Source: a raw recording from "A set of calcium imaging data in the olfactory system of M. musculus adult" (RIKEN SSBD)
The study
The authors use in vivo two-photon GCaMP imaging in adult mice at several stages of the olfactory system (sensory neuron cell bodies, their axon terminals in olfactory bulb glomeruli, and mitral/tufted cells) to compare activity during nasal airflow and during odors.

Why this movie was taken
It is one of a series of trials on the same field ("anterior3") at airflow rates 100, 200 and 300 (probably mL/min). This is rate 100, trial 3. GCaMP (variant not recorded) in olfactory sensory neuron axon terminals gets brighter when calcium rises. Both panels show the same 509 x 509 µm field. Left: fluorescence in gray, fixed contrast. Right: dF/F against the mean of 0-9 s; black no change, red +12%, yellow +32%, white +60% or more, blue -10%, cyan -20%. There are 104 frames, 0.429 s apart, 0.0 to 44.2 s, each a 3-frame running mean. Stimulus times are not recorded; onset near 13 s is only inferred from sampled trials of the series, and the end is unknown. There is no breathing trace and no motion or bleaching correction. Sniffs cannot be resolved; fast flicker or banding may be aliasing.

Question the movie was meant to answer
Does nasal airflow at this rate change calcium in the sensory axon terminals, and if so, in which glomeruli, when and in which direction?

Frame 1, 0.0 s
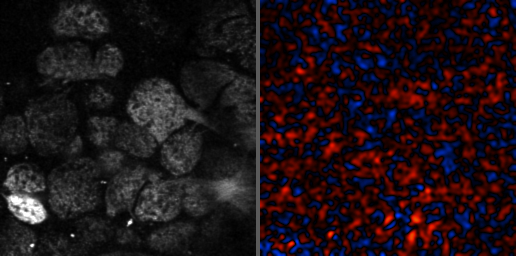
The sensory axons filmed here end in glomeruli of the olfactory bulb, seen as rounded, finely textured territories separated by dark gaps. Those gaps probably hold vessels and unlabelled juxtaglomerular cells. From other work, each glomerulus collects axons from neurons in the nose that express the same odorant receptor. Spikes arriving there open voltage-gated calcium channels, and the calcium drives glutamate release onto mitral, tufted and local cells. GCaMP in the terminals therefore reports the input to the bulb, after any presynaptic inhibition by local interneurons. Fibre bundles are also visible, one tapering away from the large bright glomerulus near the centre and another converging in a bright fan.

The experiment asks whether airflow alone drives these terminals. Many sensory neurons are known to respond to mechanical stimulation as well as odor, so airflow could recruit some glomeruli and spare or suppress others.

For now the terminals appear to be at rest: small rises and falls of dF/F are intermixed and mostly ignore glomerular outlines, as expected from noise, perhaps with some breathing-linked input. A pair of adjoining glomeruli, one especially bright, stands out in raw fluorescence, but this may reflect more GCaMP, denser axons or higher resting calcium, so it does not establish activity.

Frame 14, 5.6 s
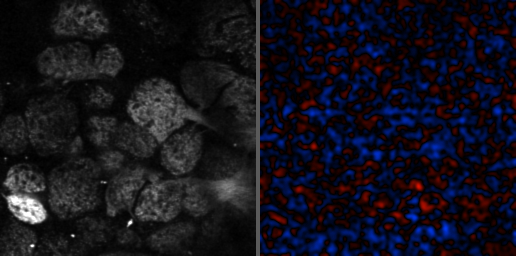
The sensory terminals remain at rest, with no glomerulus rising or falling as a unit and holding the change. The map leans slightly positive at the start and slightly negative now, but the lean reverses in between and crosses glomerular borders, often as horizontal bands. Small breathing-linked calcium changes sampled at different phases could contribute, as could brain movement or slight bleaching, and this trial cannot separate them.

The glomerulus beside the dark cleft, on the side toward the bright fibre fan, flickers more than most. Its patches of gain and loss lie side by side and change place within about a second, which suits small tissue shifts, perhaps from vessel pulsation or breathing, better than a shared increase in axonal firing. Axons carrying the same receptor should drive much of their glomerulus together.

This quiet stretch is probably before airflow onset, so it sets the reference: a convincing response must follow glomerular outlines and outlast this flicker.

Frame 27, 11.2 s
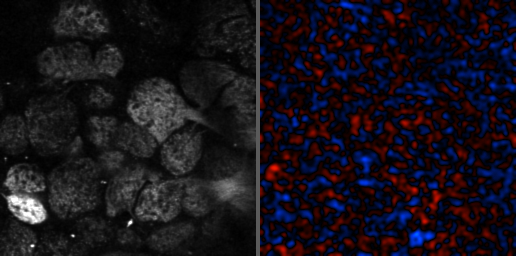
The sensory terminals are still at rest. No glomerulus has taken up a sustained calcium change, so the axons are probably still firing at their spontaneous or breathing-linked rate, before airflow onset. By 11.2 s the terminals are past the 0-9 s reference period, yet gains and losses stay intermixed, which argues against strong bleaching or slow drift in resting calcium so far.

One fluctuation follows anatomy a little better. Part of the broad, two-lobed glomerulus near the top gains slightly at 6.4 s, loses at 7.3 s and gains again at 9.4 s, then fades into the background. Breath-by-breath input to its axons, sampled too slowly, could look like this, but so could movement in depth.

Around the cleft, loss strengthens beside gain near 10 s, then weakens within about a second. The dim glomerulus just beyond holds a small patch of loss from about 9.4 s that is still there at 11.2 s. That is long for flicker, but the patch covers only part of the territory, so tissue movement remains likelier than suppression of its terminals.

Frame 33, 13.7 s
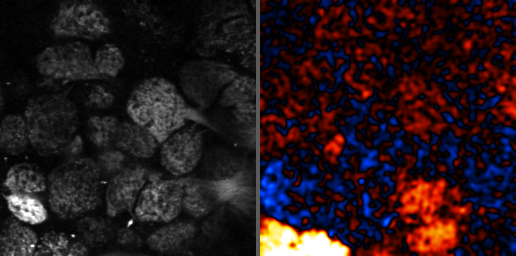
The sensory axons of a few glomeruli have begun a strong, selective calcium rise, the first convincing response of the trial. By 13.3 s two dim adjoining glomeruli at the lower edge, below the bright pair, have climbed steeply. By 13.7 s they reach the top of the dF/F scale and brighten in raw fluorescence. The glomerulus beside the cleft and the dim one beyond it rise with them more weakly, each now gaining across most of its area, which motion explains poorly; in the dim one the gain replaces a patch of loss that lasted until about 12.9 s. Smoothing across frames leaves no reliable order among the four.

The timing fits the inferred airflow onset. Spikes probably arrive together in axons sharing a receptor and open terminal calcium channels, but mechanical drive cannot be separated from trace odor in the air.

The bright pair shows only a loss of a few percent that moves between its members. The lower one dips at 11.6-12.4 s and eases by 13.3 s as its neighbours start to rise; the upper one then holds more of the loss, no larger than its earlier swings. Neither is a sustained fall yet, so movement or a small change in spontaneous input is a sufficient explanation.

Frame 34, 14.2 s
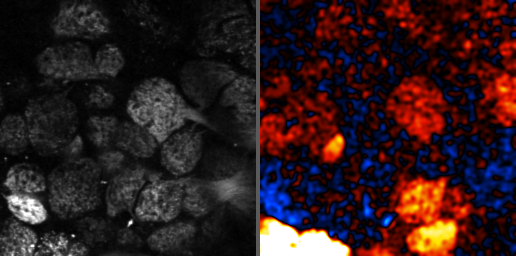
The calcium response is spreading to more sets of sensory terminals while it strengthens where it began. The large central glomerulus now gains weakly across nearly its whole outline, while its tapering fibre bundle shows no clear gain, as expected if calcium enters mainly at release sites. The large dim glomerulus and its neighbour at the field's edge also gain weakly. A small glomerulus beside the large dim one and another at the far edge, beyond the central bundle, rise more clearly. The glomerulus beside the cleft and the dim one beyond keep climbing. The first two responders are at the top of the dF/F scale, but raw fluorescence shows that they are still rising fast, their gain more than half as large again as at 13.7 s.

Close neighbours of the central glomerulus stay near baseline, which argues against a shared brightness change and for receptor-specific input. Late joiners may be driven less strongly, crossing the noise later, rather than starting later. Another breath could also add input, but breaths are not resolved.

The bright pair's loss eases in the upper member while the lower, brightest one begins to fall. This comes after the neighbours' rise, as expected if their activity recruits inhibition, but it is still only a few percent. Weak loss around the fibre fan crosses tissue borders, so suppression remains unproven.

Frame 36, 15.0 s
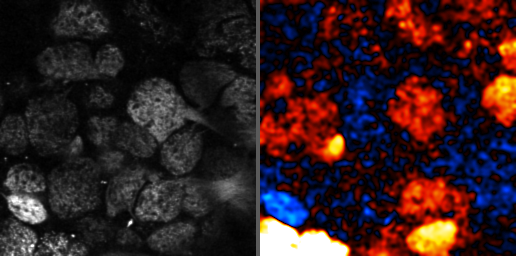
The sensory terminals no longer follow one shared time course: input to some glomeruli is still building while in others it already wanes. The small glomerulus beside the large dim one keeps climbing, and so does the far-edge glomerulus, joined by its neighbour just above. The large dim glomerulus now gains over most of its area, and a small dim one above it and a dim patch at the top edge are still rising. The strongest responders crest at about 14.6 s, visible in raw fluorescence. The glomerulus beside the cleft falls back after 14.6 s, while the dim one beyond it and the central one roughly hold. A shared brightness change could not produce this. Receptor-specific firing, adaptation in the nose or presynaptic inhibition probably could, although movement may contribute beside the cleft.

The bright pair's loss now clearly fills the lower, brightest member and respects its outline, deepening from about 6% to 12% since 14.2 s. That favours a real calcium drop, perhaps less spontaneous firing or inhibition from its strongly driven neighbours. The steep fall follows their rise by under a second, so such inhibition is possible, but a direct effect of airflow on its own axons would look the same.

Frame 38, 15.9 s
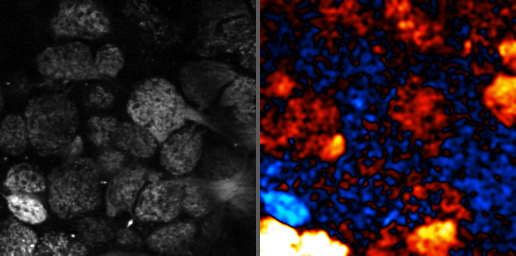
Calcium input is now receding in most responders, the strongest included. The glomerulus beside the cleft falls in two steps, from gain across most of its area to scattered patches near baseline by 15.9 s. The central glomerulus fades more gently, and the small one beside the large dim one passes its peak. The first two responders still exceed the dF/F scale, but raw fluorescence shows the second down to nearly 60% of its peak gain and the corner one to about 80%. In these terminals, pumps and exchangers are probably removing calcium faster than spikes admit it. Receptor-neuron adaptation, presynaptic inhibition or the trough between breaths could each explain this, so it need not mean airflow has stopped.

The far-edge glomerulus keeps most of its gain, the dim one beyond the cleft about two thirds of it, and the small dim one above the large dim one is only now cresting, so decline is not simultaneous.

The lower bright glomerulus loses slightly more, still within its outline, consistent with reduced tonic input. Loss also broadens around the fibre fan but crosses glomerular borders, so movement or a diffuse background change may contribute there and exaggerate the fading of weak responders.

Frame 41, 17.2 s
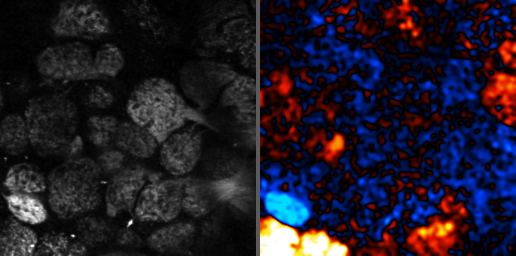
Calcium input is now falling in nearly all the responding terminals, at different rates. The central glomerulus sinks to near baseline, mostly by 16.7 s, and the large dim one loses nearly all its gain. The far-edge glomerulus, its neighbour and the dim one beyond the cleft drop clearly but stay well above rest, and the small one beside the large dim one weakens less. Part of the second strong responder has dropped off the top of the dF/F scale; in raw fluorescence it has lost about 60% of its peak gain and the corner one about a third, so the decline that began after 14.6 s reaches even the most strongly driven axons.

Mild loss spreads across non-responding tissue, so a diffuse shift may help erase weak gains, but the far-edge drop is too large for that alone. Clearance probably outpaces entry as receptor neurons adapt or presynaptic inhibition builds; in other work, reduced responses after prolonged odor were traced to adaptation in the nose rather than at the terminals (PMC4585128). Airflow may also have ended, and the decay cannot tell which.

The lower bright glomerulus moves the other way from recovery, its loss deepening evenly within its outline. That strengthens the case for a real fall in tonic calcium, by withdrawn input or lasting inhibition.

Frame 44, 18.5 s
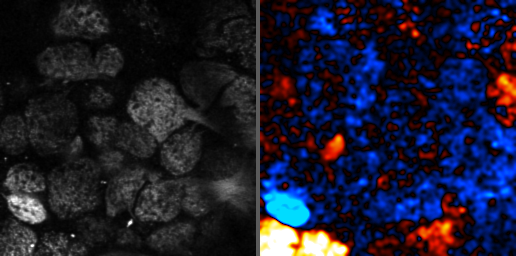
Airflow-associated input is narrowing to a few sets of sensory terminals. The large dim glomerulus has lost all its remaining gain, and the neighbour above the far-edge glomerulus fades to scattered patches. The far-edge glomerulus keeps a strong core while its margins weaken, and the small one beside the large dim one declines only slightly. That slow decline probably reflects continuing calcium entry against clearance, although slow indicator decay could prolong it. The two strongest responders have stopped falling: from about 17.6 s their raw fluorescence holds at about 40% and 60% of peak gain, so fast adaptation has given way to a steadier drive.

The lower bright glomerulus is now uniformly at or near the bottom of the dF/F scale, and raw fluorescence puts its loss at just over a fifth. Its fall has slowed sharply without recovering, suggesting sustained withdrawal of tonic input or lasting presynaptic inhibition.

The glomerulus beside the cleft has slipped slightly below its reference, and a dim one next to the central fibre bundle shows mild loss roughly within its outline. Because weak loss also extends across borders around the fibre fan, movement or diffuse background change remains likely, so neither is clearly suppressed.

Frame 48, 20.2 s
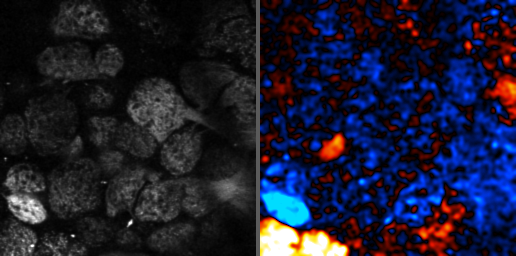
The terminals have settled into a sustained, selective pattern, with slower decay than around 17 s. The small glomerulus beside the large dim one holds its gain almost unchanged, and the two strongest responders stay mostly off scale. Calcium entry there probably still nearly balances clearance, as expected if drive continues. A slow indicator could stretch the plateau, but the earlier, faster fall in other glomeruli makes that unlikely as the whole explanation. The far-edge glomerulus loses some of its core, and the dim one beyond the cleft thins to weaker patches, so their input is probably still adapting or being inhibited.

The lower bright glomerulus stays near the bottom of the scale, showing no recovery while its responding neighbours remain active.

Beside the cleft, loss deepens from about 19.3 s, but as streaks next to narrow bands of gain. Axons sharing a receptor should change more evenly, so a small tissue shift is likelier than suppression.

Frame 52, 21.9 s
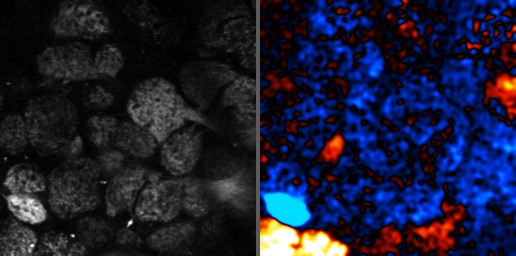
The sensory terminals keep their selective pattern, with calcium input sustained in the strongest sets and little further decay. The two strongest responders stay mostly off scale, and raw fluorescence shows them steady. The far-edge glomerulus stops declining and its core regains a little from 21.0 s, so the adaptation or inhibition I proposed there is not progressing steadily. The small glomerulus beside the large dim one slips slightly, while the dim one beyond the cleft keeps a patchy gain. The small dim glomerulus beside that one, which had gained weakly around 15-16 s and then faded, gains weakly again from 21.0 s, so its axons probably receive faint input.

The lower bright glomerulus is now evenly at the bottom of the dF/F scale. Its raw fluorescence is still sinking slowly, to about a quarter below rest, so tonic calcium continues to fall rather than adapting back.

The central glomerulus drifts from near baseline to mild loss. Part of that loss runs along its margins, and similar loss spreads through neighbouring tissue, so slight movement, bleaching or a diffuse change is likelier than suppression of its axons. The smaller lobe of the glomerulus near the top also holds a mild loss, equally uncertain.

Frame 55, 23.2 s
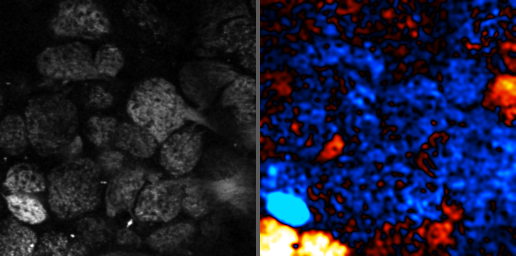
The sensory terminals maintain their selective input with little net change, about ten seconds after the response began. The far-edge glomerulus, whose core regained a little earlier, now gains across a slightly wider area. This suggests that its axons still receive drive and that adaptation or presynaptic inhibition has not shut them down. The two strongest responders begin to slip, with more of each dropping below the top of the scale and raw gain down slightly from 22.3 s. The lower bright glomerulus remains at the bottom, and its raw fluorescence is near its lowest, about 27% below rest.

Weaker inputs keep waning: the dim glomerulus beyond the cleft retains gain mainly toward one side, and the faint gain in the small dim one beside it thins to scattered patches.

The glomerulus below the central fibre bundle develops a thin crescent of gain along the margin facing the central glomerulus, while the rest of it stays near baseline or slightly below. Shared axonal firing should fill more of its territory, so a slight tissue shift is likelier than a local response.

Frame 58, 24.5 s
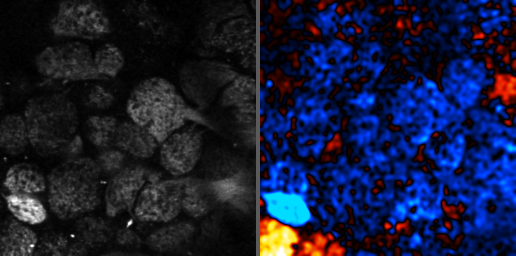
Calcium input is now collapsing in the strongest sensory terminals, ending their roughly ten-second response. Both leave the top of the scale: the corner glomerulus falls to about half that level or a little more, and its neighbour to a weak gain, mostly after 23.6 s. The far-edge glomerulus loses much of its core gain, with its lower part slipping just below reference, the small one beside the large dim one weakens, and the one beyond the cleft breaks into patches.

Earlier declines were staggered; this near-simultaneous fall suggests that shared drive has been withdrawn, probably because airflow stopped, with clearance now emptying the terminals. A long breathing trough could look similar in one trial, but the same terminals collapse within a second of this time in other trials at all three airflow rates, which breathing would not do. The stimulus end itself is unrecorded.

The lower bright glomerulus turns at the same moment. It still sits near the bottom of the dF/F scale, but its raw fluorescence has risen from about 27% to 23% below rest since 23.6 s, so its tonic calcium is starting to return as the excited terminals empty. The central glomerulus's mild loss now follows its outline better, weakening my case for movement alone, although the surrounding tissue also loses signal.

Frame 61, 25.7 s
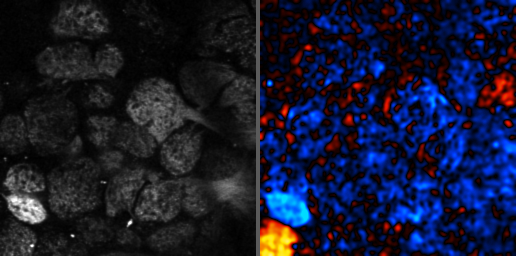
Tonic calcium in the lower bright glomerulus is recovering clearly as the strongest terminals empty. Its loss leaves the bottom of the dF/F scale over 24.9-25.7 s and lightens across most of its outline, continuing the upturn that began near 24.0 s. This recovery together with the collapse of its excited neighbours links the suppression more firmly to the stimulus period, probably through returning spontaneous firing or release from presynaptic inhibition.

The second strong responder falls to near-baseline specks, and the small glomerulus beside the large dim one fades to faint patches. The corner glomerulus empties more slowly and stays well above rest, while the far-edge one divides: its upper lobe holds a modest gain and its lower part stays at or just below reference. Two sets of axons may end in this territory, and some input to the upper one may persist, so complete withdrawal of drive is not established.

The central glomerulus now gains along one margin while loss remains toward the opposite side, so I give movement more weight again than at 24.5 s.

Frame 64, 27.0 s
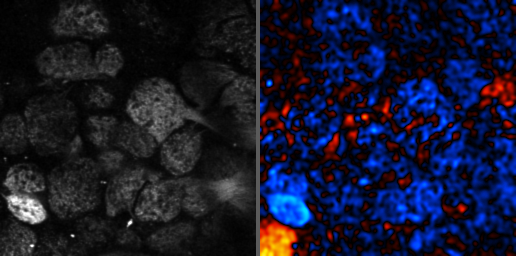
The sensory terminals are now in a slow tail of recovery: the rapid calcium collapse is over, but baseline has not returned everywhere. The corner glomerulus dims further but remains far above rest, at about a fifth of its peak gain, while its former partner stays at near-baseline specks. The upper lobe of the far-edge glomerulus sinks to its smallest gain at 26.6 s, then turns upward by 27.0 s. Because these two persist while others have emptied, slow indicator decay alone is an unlikely explanation; residual input to these receptor sets, or slower clearance after a larger calcium load in the corner one, is more probable.

The lower bright glomerulus lightens a little more but remains clearly below reference, about half recovered, so its tonic input is returning gradually. Its upper partner again shows mild loss across much of its territory, too weak to separate from movement.

Thin gains line the lower margin of the central glomerulus and that of a small one near the fibre fan, with mild loss beside them. Shared firing should fill whole glomeruli, so a slow tissue shift probably causes these edges.

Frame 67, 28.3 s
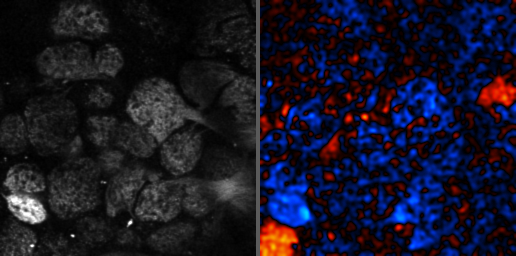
The sensory terminals keep recovering unevenly: one suppressed set regains calcium, one excited set still drains and another is rising again. The lower bright glomerulus lightens across most of its outline, leaving its deepest loss in a small patch at one margin. Its tonic firing is probably returning, or presynaptic inhibition is lifting, and the lingering edge could be slight tissue displacement.

The far-edge glomerulus gains in every frame from 27.0 s, but only in its upper lobe, which fills evenly to a sharp border; the lower part of its earlier response stays slightly below reference. Clearance alone should have lowered the signal, so input to the upper lobe's axons has probably returned, perhaps with breathing. That sharp division suggests two receptor sets lie side by side here. The corner glomerulus declines slowly and stays well above rest, which fits residual drive or slow clearance of a large load.

The small glomerulus beside the large dim one now holds a weak but more compact gain, too modest to call renewed firing. Loss beside the cleft breaks up, while the central glomerulus keeps its mild loss and thin marginal gains, still best explained by tissue shift.

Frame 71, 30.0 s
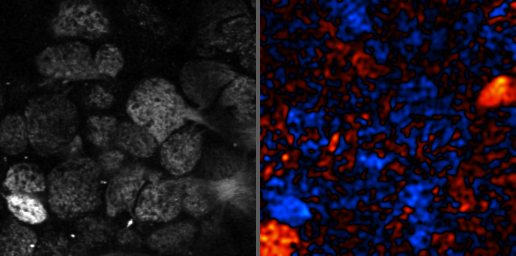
The upper lobe of the far-edge glomerulus keeps receiving renewed calcium input, rather than simply clearing an earlier load. Its gain climbs through each successive frame to about 60% of its first peak and fills the lobe evenly, while the lower part that responded at onset stays near or just below reference. Meanwhile the corner glomerulus sinks, so a shared brightness change cannot explain both. This rise strengthens the case for returning drive that I made at 28.3 s. Breathing-linked firing, an off-response to airflow or easing presynaptic inhibition could each supply it, and this trial cannot choose among them.

The lower bright glomerulus keeps a fairly even loss of several percent, its recovery pausing after about 28.7 s, so tonic input is still only partly restored. The small glomerulus beside the large dim one shrinks to a streak of gain, which does not support renewed firing there.

Weak gains appear around the fibre fan and in part of the two-lobed glomerulus near the top, while the central glomerulus's loss lightens. These cross borders, so a diffuse shift or tissue movement is likelier than recruitment.

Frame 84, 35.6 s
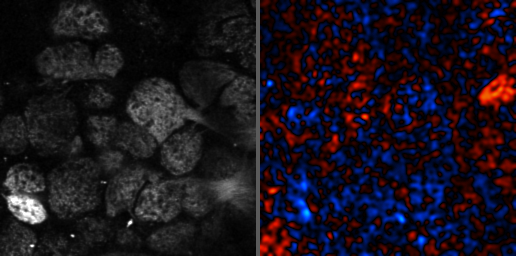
The system is nearing rest, with both the suppressed and the excited terminals moving back toward their reference calcium. The lower bright glomerulus still shows loss across its outline at 30.9 s. By 32.6 s most of its interior is close to reference, so tonic input has probably largely returned, through resumed spontaneous firing or lifted presynaptic inhibition. A streak of loss persists along the margin facing the field's interior, while gains appear along the opposite margin of the pair. That pairing fits a small sideways tissue shift better than suppression confined to some axons, and it makes the exact recovery time uncertain.

The corner glomerulus drops mainly around 31-33 s and ends at a weak, patchy gain, so residual input there is fading and clearance is catching up. The far-edge glomerulus's upper lobe holds its renewed gain until about 33.9 s, then weakens to about half its first peak, still clearly above rest. Its second rise therefore outlasts the corner's tail. A small glomerulus near the field's centre shows compact loss until 31.8 s, then fades, too weak to call suppression.

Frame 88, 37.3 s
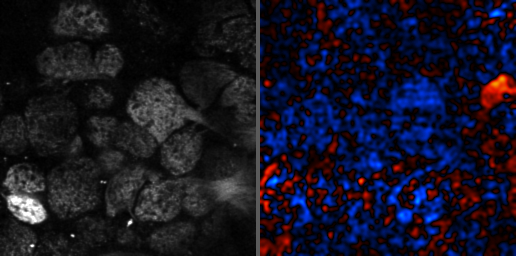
The far-edge glomerulus's upper lobe is still above rest but easing: its calcium gain declines a little further from 36.5 s, without the collapse seen when the main response ended. Its axons probably still receive input, perhaps through spontaneous or breathing-linked firing. The tissue as a whole also dims slightly over the same second, so part of this dip may not be calcium. The corner glomerulus keeps only a weak, patchy gain, so drive to the two sets has become largely separate.

The large central glomerulus drifts down too. From 36.5 s a mild loss builds in it, filling much of its upper part by 37.3 s. Less tonic input could produce this, but weak loss also spreads over neighbouring glomeruli, with horizontal banding, so a diffuse or focal shift is at least as likely.

The lower bright glomerulus stays near reference inside, and the loss streak along its inner margin weakens, as expected if that streak was displacement rather than lasting suppression.

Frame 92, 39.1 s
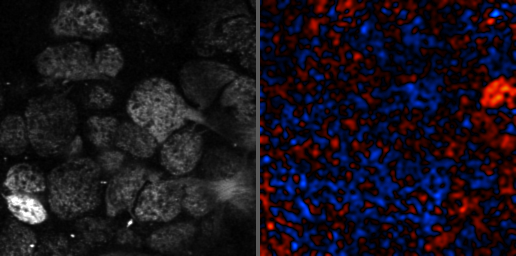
Most sensory terminals are back near their resting calcium, while the far-edge set stays active on its own. The central glomerulus's mild loss thins from 38.2 s and survives only in scattered patches by 39.1 s. Loss in neighbouring glomeruli above and beside it lifts over the same second or so. Such a brief decline, shared across glomeruli, fits a passing focal or diffuse shift better than withdrawn tonic input to one receptor set, although a common breathing-linked dip remains possible.

The far-edge glomerulus keeps a clear gain across its upper lobe. After a shallow low near 37.8 s the signal recovers slightly and becomes more even, in step with the rest of the tissue, so its axons probably receive steady input and the dip was largely shared. Weak gain also lies in the tissue below it, but crosses borders and does not establish recruitment.

The corner glomerulus fades to sparse, weak patches, as expected once clearance catches up with its residual input. The lower bright glomerulus shows no renewed suppression, and the gain along the bright pair's outer margin weakens, which again suits tissue settling.

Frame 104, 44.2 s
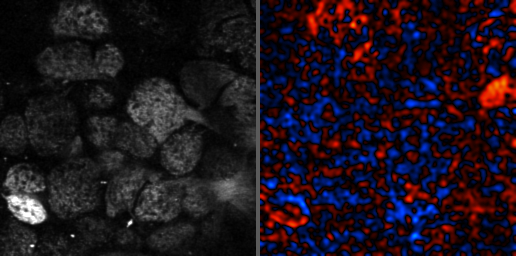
The sensory terminals end the trial mostly near resting calcium, but the far-edge set is still active. Its upper lobe holds a clear gain in every frame, and at 44.2 s fills its outline as strongly as at 39.1 s, at about half of its first peak. Clearance alone would have lowered it, so its axons probably still receive input; sideways displacement stays below about 1 µm and cannot produce an even gain confined to one lobe. The corner glomerulus and its partner show no sustained gain.

The lower bright glomerulus ends with gain along its outer and lower margins and loss along its upper and inner ones. That pattern suits displacement, so I was early in suggesting at 39.1 s that the tissue was settling. Paired gain and loss beside the cleft are equally doubtful. The topmost glomerulus gains in patches from 43.3 s, too late to tell firing from movement.

Overall, this trial supports selective excitation at the inferred airflow onset, plus sustained reversible loss in one glomerulus. Whether airflow itself or trace odor drove them, and what keeps the far-edge lobe active after the others have emptied, remain open.

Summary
Sensory neurons expressing the same odorant receptor send axons to shared glomeruli, where spikes raise terminal calcium and drive transmitter release. GCaMP reports that input after any presynaptic inhibition. The terminals stayed near rest until about 12.9 s. By 13.3-13.7 s two adjoining dim glomeruli below the bright pair had risen off scale, with the dim one beyond the cleft and, more weakly, the one beside the cleft rising alongside. The far-edge glomerulus and its neighbour, the small one beside the large dim one and, more weakly, the central one, the large dim one and a few other dim glomeruli followed within about a second. Raw fluorescence shows the strongest pair peaking at 14.6 s, falling to about 40% and 60% of peak gain by 17-18 s, holding there to about 23 s and then collapsing, probably as drive was withdrawn. The weaker responders faded from about 15 s. The lower bright glomerulus fell from about 14 s, was about 27% below rest by 23.6 s, turned upward at 24.0 s and had its interior near reference by 32.6 s. The corner glomerulus kept a slow tail until about 33 s. The upper lobe of the far-edge glomerulus, but not its lower part, regained signal from 27 s and was still raised at 44.2 s.

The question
Largely yes, for timing, place and direction. Terminal calcium changes selectively and in both directions near the inferred airflow onset. The frames at 13.7-15.0 s show the rises, with the strongest in the two adjoining glomeruli at the field's lower edge. The frames at 15.0-23.2 s show the sustained fall in the lower bright glomerulus, and those at 24.5-28.3 s show decay and recovery. Many other glomeruli stay near baseline, which argues against a shared brightness change. Two more trials at this rate, and one each at 200 and 300, show the same main responders, the same onset within about 0.1 s in the second strong responder, the same fall in the bright glomerulus and the same end near 24-25 s, so the pattern is locked to the trial and not to chance breathing. The central glomerulus and most other responders were stronger or lasted longer at the higher rates. The movie still cannot show that airflow itself is the cause, because stimulus times are unrecorded, there is no blank trial and trace odor is not excluded. In-plane movement, at most about 1 µm, does not alter the main traces, but it and diffuse drift leave losses of a few percent elsewhere uncertain.

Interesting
1. The brightest glomerulus loses signal beside the strongest responders. This could mean its tonically active axons are silenced or presynaptically inhibited. The loss is secure: it recurs in every trial examined and deepens from about 27% at rate 100 to 34% and 41% in the single trials at 200 and 300. Its steep phase follows the neighbours' rise by under a second, which inhibition or direct suppression in the nose would both allow. Local GABA-B blockade or imaging of the cell bodies in the nose would separate the two.

2. Response durations differ: the glomerulus beside the cleft faded within about two seconds, while the strongest pair dropped to a plateau and held it to about 23 s. Receptor sets may adapt differently or be driven at different strengths. Drive probably matters, because several of the glomeruli that fade here stay raised for about ten seconds at 200 and 300; the small one beside the large dim one does the opposite at 300. I am moderately confident, with one trial at each higher rate. Repeated graded airflow with simultaneous cell-body imaging would test it.

3. The far-edge glomerulus's upper lobe rose again after the others decayed. The gain stops at a sharp border inside the territory that responded at onset, so two receptor sets probably lie side by side there. A late gain in the same lobe appears in every trial examined, so displacement is unlikely; an off-response, lifting inhibition or lasting input could explain it. I am fairly confident of the late gain and not of its cause. Longer recordings with a breathing trace and blank trials would help.

